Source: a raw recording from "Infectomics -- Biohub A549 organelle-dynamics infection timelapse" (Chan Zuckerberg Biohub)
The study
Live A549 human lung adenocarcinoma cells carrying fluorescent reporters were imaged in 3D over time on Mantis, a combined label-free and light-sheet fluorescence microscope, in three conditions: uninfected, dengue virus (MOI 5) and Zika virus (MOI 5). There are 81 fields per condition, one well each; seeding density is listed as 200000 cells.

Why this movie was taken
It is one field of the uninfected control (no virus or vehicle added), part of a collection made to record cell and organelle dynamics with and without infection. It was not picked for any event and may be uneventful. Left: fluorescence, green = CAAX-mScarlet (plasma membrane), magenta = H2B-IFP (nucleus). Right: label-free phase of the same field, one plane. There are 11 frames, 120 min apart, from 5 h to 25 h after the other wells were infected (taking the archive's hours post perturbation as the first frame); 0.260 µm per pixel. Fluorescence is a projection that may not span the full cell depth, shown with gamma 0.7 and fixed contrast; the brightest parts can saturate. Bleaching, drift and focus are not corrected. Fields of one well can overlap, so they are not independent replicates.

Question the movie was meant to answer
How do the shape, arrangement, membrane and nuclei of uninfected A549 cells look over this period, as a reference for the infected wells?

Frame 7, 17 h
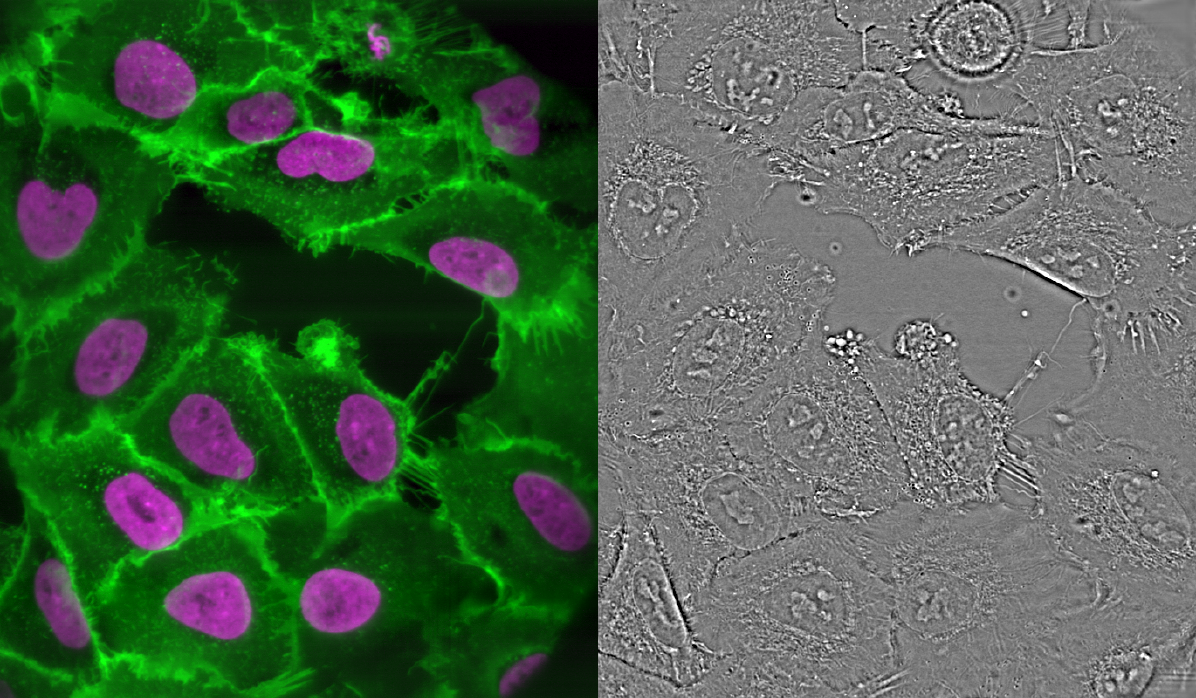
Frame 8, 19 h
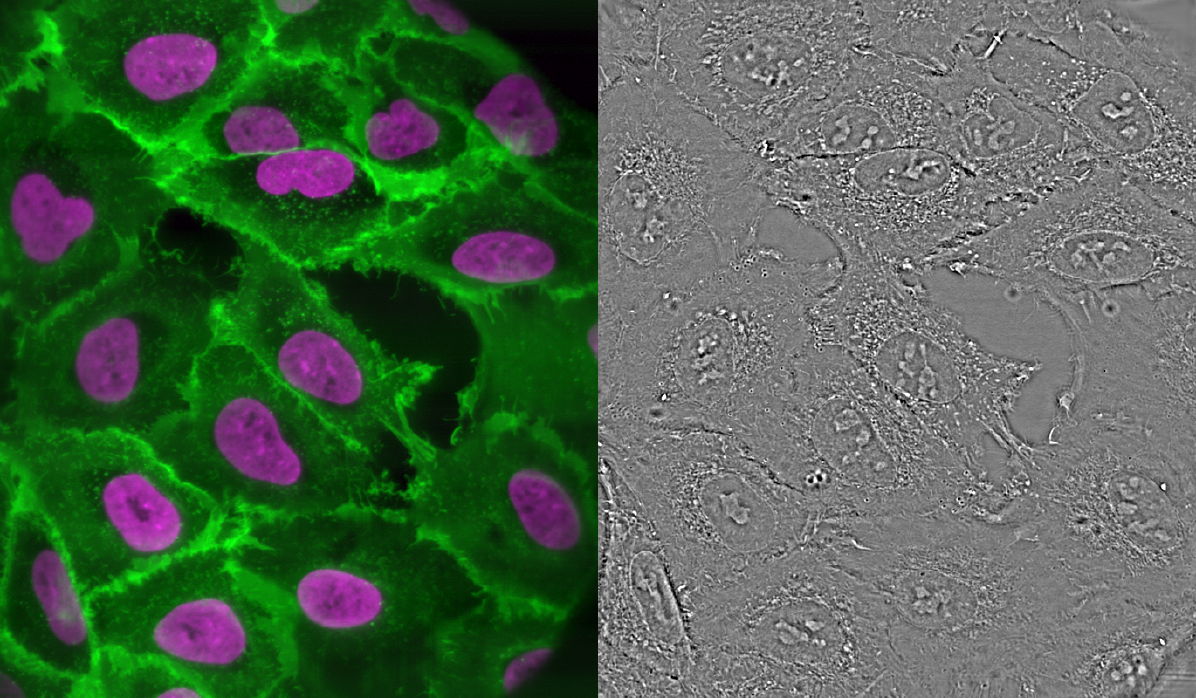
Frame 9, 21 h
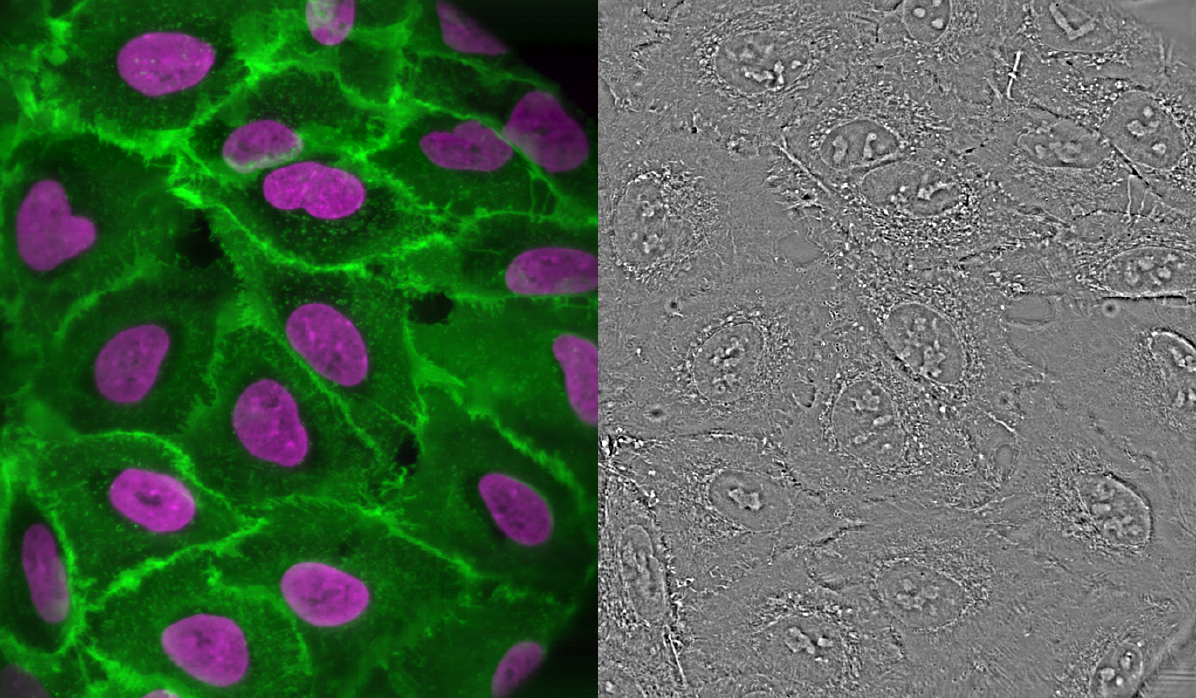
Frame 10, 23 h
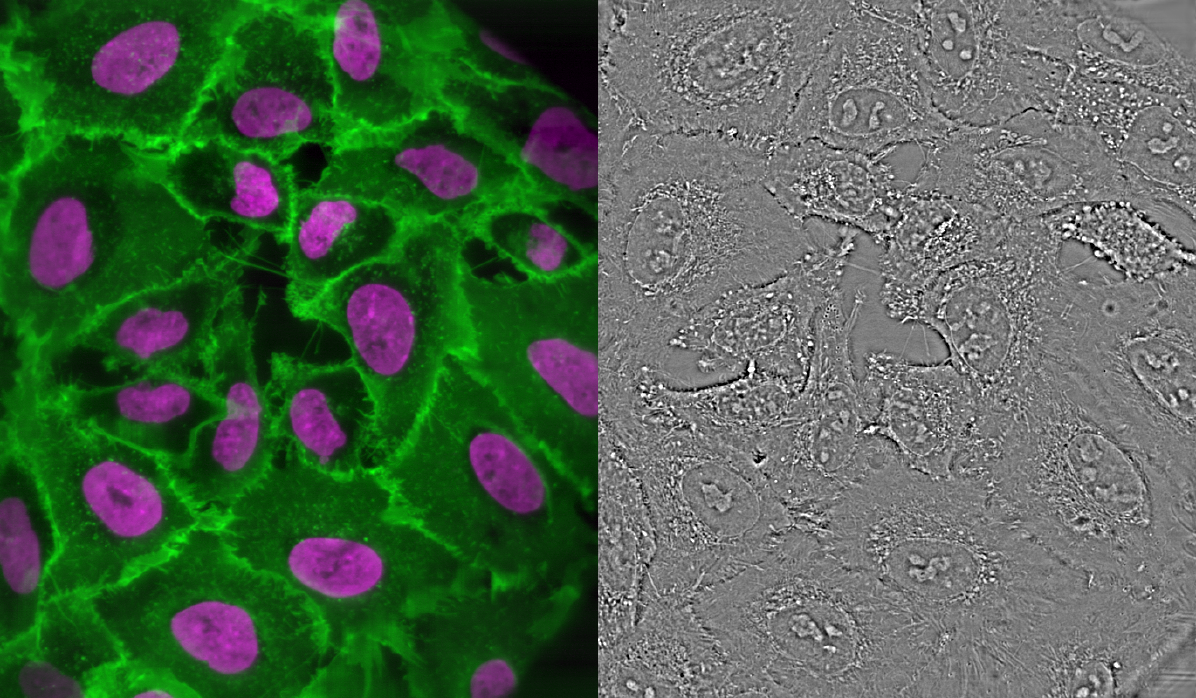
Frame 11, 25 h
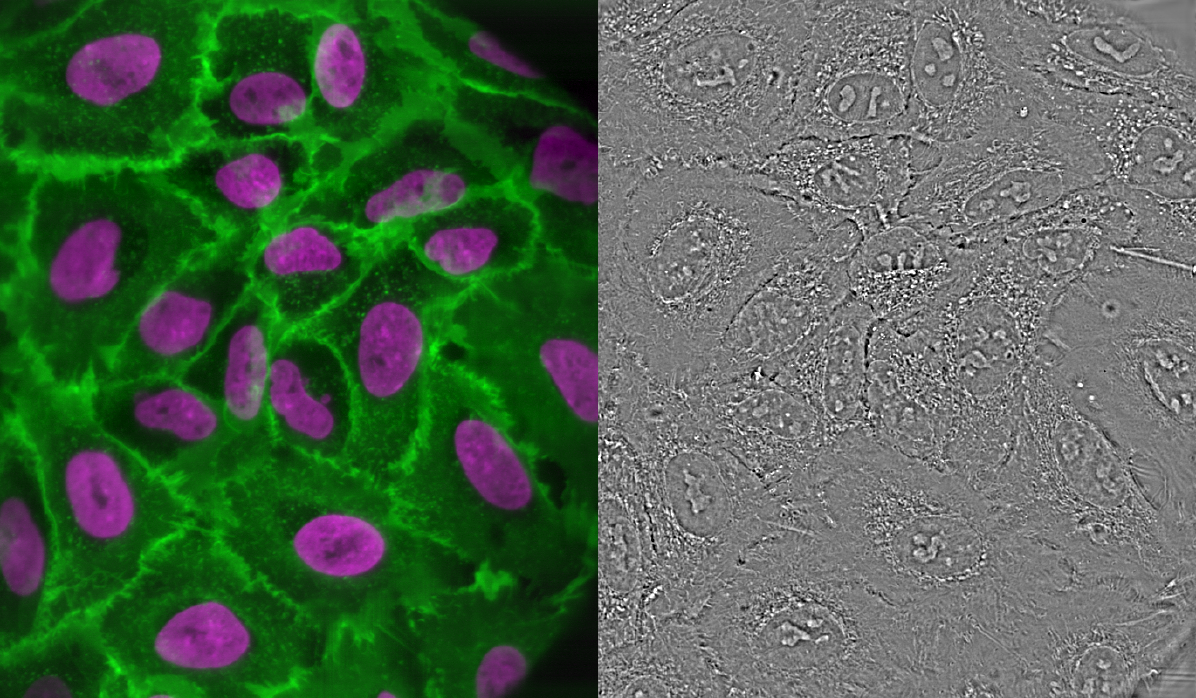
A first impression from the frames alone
Cells that had bordered the gap divide together just after it closes. Seen: at 21 h each parent has one large interphase nucleus. By 23 h three of these positions hold pairs of small nuclei, and the right-edge cell is compact with a small nucleus. Only about three other divisions were caught in the previous 16 h. The three clear parents were front-row cells facing the gap, and they come from both original groups, so shared lineage cannot explain all of them, although the two lower parents were already neighbours at 5 h and could be sisters. Known: in other epithelia, stretch can push G2 cells into mitosis through Piezo1, and spreading promotes cell-cycle progression. Inference: spreading into the gap may have gated or released these cells. With about 16 cells and a cycle near one day, one or two divisions per 2 h are expected anyway, so chance remains plausible.

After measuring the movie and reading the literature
Three neighbouring uninfected cells divide together
Three neighbouring lung cancer cells really did divide within the same two hours, just after the space between them had nearly filled in, but neighbouring cells in other fields also divided together beside open space or in already filled areas, so this one event does not show that filling the space caused it.

What the closure claim needs comes first. It needs a blinded count over many fields, a cell-cycle reporter and perturbation; none can be done here. The smaller tests that can be done do not establish it.

The divisions are seen. Between 21 and 23 h three of 16 cells (a fourth, at the edge, is probable) are each replaced by two nuclei about half the size. Daughter H2B sums are 1.06, 1.27 and 1.15 of the parent, rough because they come from projected display values. Other nuclei are matched across the interval, and phase shows separate cells, so projection or arrivals did not make the pairs. The gap had shrunk from 2419 um2 at 15 h to 532 um2 at 19 h, with small holes left at 21 h.

Evidence for a link to closure is weak. Three of seven front cells and none of eight rear cells divided (p = 0.077, labels made after the fact). Distance to the gap does not single out the three (p = 0.11-0.25), and is borderline with the uncertain fourth (0.049-0.073). The bridging cell did not divide, and a front cell divided at 13 h with the gap open.

Other fields show pairs without a large closure just before: two touching cells in 006002 at 21-23 h, in a mostly packed sheet though small holes opened and closed nearby; two by 9 h in the same field with open space; two in 007001 beside a gap still open. None is a triple. Isolated divisions in 006002 and 002002, and paired ones in the dengue field, fell as gaps narrowed, which fits either reading.

Chance is adequate but not overwhelming. An assumed 22-h cycle makes a triple likely somewhere in ten intervals (0.55). The rate I counted is lower, 21 divisions in 737 cell-intervals, giving 0.09-0.15, or 0.24-0.36 with the late rate of the other fields. This went against my first reading, and I lowered my confidence. Nine of 21 divisions fall in the last two intervals, which hold 24.6% of cell-time (P = 0.051; 0.18 without this movie), so a late rise is only suggested.

Mechanism is untested. In MDCK, dense sheets released into space show a mitotic burst, but sheets of 1,000-2,200 cells/mm2 do not; this field has 570-670. Sister synchrony, known elsewhere, could join the two lower cells, not the lobed cell.

Conclusion: a real three-cell cluster in one field. No specific closure cue is needed (about 75%, judgement). The archive has no paper.

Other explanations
1. Closure or spreading releases G2-held cells (Piezo1, or E-cadherin/Wee1): about 6%. For: 3 of 7 front vs 0 of 8 rear cells, Fisher p = 0.077; 4 of 7, p = 0.026 (my own labels, made after seeing the result). One isolated division each in 006002 (13 h) and 002002 (17 h) fell within a few hours of nearby gaps narrowing, and the dengue pairs came as a hole narrowed. Against: distance to the gap, exact permutation p = 0.11, 0.23, 0.25 at 15, 17, 19 h; with the fourth cell 0.073, 0.049, 0.071, borderline. The bridging cell, 13-16 um from the gap, did not divide; a front cell divided at 13 h with the gap open. Density 570-670 cells/mm2 is below MDCK sheets that did not respond, though A549 may differ.
2. Sister synchrony of the two lower cells: plausible, untested because their birth precedes the film; cannot include the lobed cell. Part of the best explanation.
3. Well-wide late rise or plating synchrony: suggestive at most. Part of the best explanation.
4. Hours of spreading favour cycle entry of front cells: about 15%. Fits the front/rear contrast; G1/S cannot be seen here, so untested.
5. Immigrants or segmentation error: under 2% for the three pairs; open for the right-edge cell.

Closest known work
Nearest opened: PMC7617330 (Donker 2022; passages read). Releasing dense MDCK sheets gives a mitotic burst within 1-2 h from G2-held cells, back to basal within 4 h. Same: mitosis in sheets given free space. Differs: follows opening of space, not closure; low-density sheets show no change; here cells are sparse A549 with free space for over 14 h.
PMC7018508 (Kuchen 2020; passages read): cycle lengths correlate in sisters and cousins in neuroblastoma cells. Same: related cells divide at similar times. Differs: lineage known there, unknown here.
Not opened, search openings only: PMC6381790 (stretch and division in Xenopus tissue), PMC12571905 and PMC10530101 (restate that stretch promotes division via Piezo1), PMC13494834 (expansion after confinement). The original Piezo1 paper was not found in the search.
No A549 report of a burst at gap closure appeared. What is left as new: a single three-cell coincidence in one field, with no demonstrated cause.

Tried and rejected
Spatial clustering: mean pair distance 55.7 um, as tight in 8.6% of random sets (16% with the fourth cell), not significant. Whole-frame gap threshold took in nuclei and the dark corner; replaced by a nucleus-masked central measure that recovers the visible gap in frames 6-8. It was not applied to other fields, so their gap state is by eye. Field-overlap correlation gave inconsistent offsets; overlap unresolved. Assumed late shares of cell-time replaced by measured ones.
Needed but not possible here: a blinded count over all 81 uninfected fields, finer time sampling, a cell-cycle reporter, Piezo1 or Wee1 perturbation. The claim of a closure cue therefore stays untested beyond this small sample. My tally is by eye and unblinded; field 008000 gave only isolated divisions.

